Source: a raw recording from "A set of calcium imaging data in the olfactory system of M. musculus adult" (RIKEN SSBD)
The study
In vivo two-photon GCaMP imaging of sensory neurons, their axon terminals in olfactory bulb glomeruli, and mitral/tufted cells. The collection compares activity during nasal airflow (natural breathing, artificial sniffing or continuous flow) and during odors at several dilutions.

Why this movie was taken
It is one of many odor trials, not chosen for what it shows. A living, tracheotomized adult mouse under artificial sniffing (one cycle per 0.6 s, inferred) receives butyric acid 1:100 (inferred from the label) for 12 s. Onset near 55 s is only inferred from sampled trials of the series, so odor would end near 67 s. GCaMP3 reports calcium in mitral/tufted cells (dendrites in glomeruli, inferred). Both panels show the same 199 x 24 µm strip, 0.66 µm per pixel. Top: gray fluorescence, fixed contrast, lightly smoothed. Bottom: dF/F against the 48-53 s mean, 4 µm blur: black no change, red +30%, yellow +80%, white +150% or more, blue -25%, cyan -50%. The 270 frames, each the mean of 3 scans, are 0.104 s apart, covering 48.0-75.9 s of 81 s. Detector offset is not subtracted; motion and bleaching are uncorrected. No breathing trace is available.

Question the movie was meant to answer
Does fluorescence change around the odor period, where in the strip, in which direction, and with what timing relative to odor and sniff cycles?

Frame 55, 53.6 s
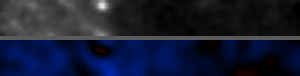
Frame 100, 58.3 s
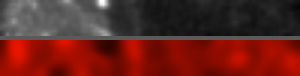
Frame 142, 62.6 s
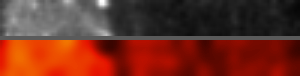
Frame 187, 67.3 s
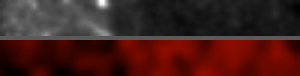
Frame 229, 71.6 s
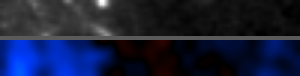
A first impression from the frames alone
The late-recruited tissue is also the last to stop, which a simple odor-threshold difference does not explain. The neuropil is near maximal on the first sniff, while the tissue is barely raised at 55.9 s, builds over four pulses, and outlasts the neuropil by several sniffs. Inference: if the tissue were simply less sensitive and waited for concentration to build, it should drop out first during washout. The opposite order points to slower dynamics: a slowly integrating input, slower odor clearance at its part of the epithelium, or recurrent excitation. One slow process could link gradual recruitment, the 0.13 s lag and the prolonged offset. Strong adaptation of a sensitive neuropil is the main alternative for the offset.

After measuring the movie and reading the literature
Dim region peaks later and fades later
In all four trials from one spot in a mouse olfactory bulb, a dim strip took two to three sniffs to reach its peak odor response and faded over about two seconds, while its bright neighbour peaked almost at once and then fell silent below its starting level, so the stopping order does not prove that the dim strip is simply slow.

What could not be tested comes first: there is no odor trace, blank, second dilution or image of the sensory axons. Causes are therefore inferred. The counts cover four trials of one field, one odor and one dilution.

In clean air the bright neuropil and the dim tissue pulse together with each artificial sniff. With odor, in 4 of 4 trials, the neuropil is near its top on the first sniff; the dim tissue reaches 42-51% of its top, then 88-92%, then its top on sniffs three or four. The dim tissue is not silent at first: its first rise is at least as large as later odor pulses in 4 of 4 trials, and the cited frame at 55.9 s caught it partly in a trough. A first sniff cut short by valve timing could lower its first peak.

At odor end the dim tissue falls to half later than the neuropil in 4 of 4 trials. My first report called its next pulse full odor size. That was wrong. Its rise is clean-air size, and after fitting the sinking pedestal it lies between clean-air and odor size, in 4 of 4 trials. The late response is mostly a fading pedestal carrying clean-air pulses. This weakens lingering odor and strengthens after-activity inside the bulb.

The neuropil meanwhile drops about 30% below its starting level and loses about 90% of its clean-air pulses, 4 of 4 trials. The separately processed lower panel shows the drop too. Because the neuropil is suppressed, its early stop cannot exclude a sensitivity difference combined with adaptation, the alternative the first reader named.

One slow linear filter does not link recruitment, lag and tail: it would erase the sniff rhythm, and the lag is mostly the neuropil firing earlier. Separate rise and fall constants with a delay fit best in 4 of 4 trials, but with an added parameter; without a delay a single constant is nearly as good, so a slow multiplying process remains open.

Processing: three scans per frame at 0.104 s and smoothing blunt pulse heights but cannot create shifts of half a second or more. The unknown black level inflates dim-tissue percentages. The excerpt ends before full recovery. The next trials start from similar baselines (0.235-0.257), so lasting bleaching is unlikely to explain the drop.

PMC6397951 already shows glomeruli that differ in rise and persistence. What remains is a repeatable example, sniff by sniff, with lost airflow pulses beside a fading neighbour. The source paper was not found.

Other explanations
A. One slow LINEAR filter giving build-up, lag and tail: about 5%. AGAINST: filtering N predicts sniff amplitude 0.04-0.06 where W has 0.41-0.44, and too small a tail, 4 of 4; lag is mostly N advancing. Peak-height fits with separate rise and fall constants plus delay beat a shared constant plus delay in 4 of 4 (RSS 0.009 v 0.108; 0.104 v 0.228; 0.059 v 0.105; 0.027 v 0.093; rise 0.31-0.53 s, fall 0.92-1.34 s), with one more parameter on 14 points. FOR some shared process: without the delay, one constant is nearly as good (0.119 v 0.101; 0.228 v 0.172; 0.106 v 0.090; 0.151 v 0.150), and a slow gain multiplying each sniff is not excluded.
B. Slower odor arrival and clearance at W's part of the epithelium: about 15%. FOR: late at both ends; the extra pulse is larger than clean air after pedestal fitting, 4 of 4. AGAINST: by its rise it is clean-air size, 4 of 4; does not explain N's silence.
C. Tonic or recurrent after-activity in the bulb: about 25%, raised after the recheck. FOR: clean-air-size pulses on a fading pedestal, 4 of 4. AGAINST: the fitted extra pulse is still above clean air; onset not explained.
D. Slow calcium or indicator decay in W, motion or bleaching: about 5%. AGAINST: repeats; N decays in 0.2-0.3 s, though kinetics could differ in W.
E. Light from N into W: rejected for the tail, since N is below baseline then and the tail is present far from N (W3).

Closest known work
Nearest opened: PMC6397951. Mouse bulb calcium imaging in which some glomeruli decline quickly at odor offset, others persist, others rise slowly; onset latencies are glomerulus-specific over about 150 ms. Same: neighbouring areas differ in rise and persistence. Differs: juxtaglomerular and mixed cells, 2 s odor. Left as new, in passages read: sniff-by-sniff comparison under a fixed artificial rhythm, and loss of clean-air pulses in the early area beside a fading neighbour, 4 trials.
PMC13684750 (opened): metabolism-generated odorants give slow, accumulating, weakly sniff-modulated responses. Differs: W stays strongly modulated and the stimulus is an acid.
PMC6597857 (opened): M/T latencies and durations vary under artificial inhalation; single inhalations.
PMC3610170 (opened): habituation across sniffs in M/T glomeruli; no offset-order comparison in passages read.
PMC8369031 (opened): adaptation review; background.
PMC4585128 (not opened; abstract): glomerular habituation after 30 s odor.

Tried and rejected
Withdrawn: 'one extra full odor-size pulse' (amplitude 0.82), an effect of measuring only the fall; see a check. Single-exponential filter on N: R2 0.75-0.79, wrong modulation and tail. Pure delay of 0.70 s: R2 0.83-0.85, a better fit than the filter but confounded by the 0.6 s period and not a mechanism. First peak-height fits in a check often stayed at their starting value; replaced by multi-start fits in a check (fall constants stayed unused in shared models). Phase of late W pulses: intermediate, not decisive. N phase after odor is meaningless because N has almost no modulation.

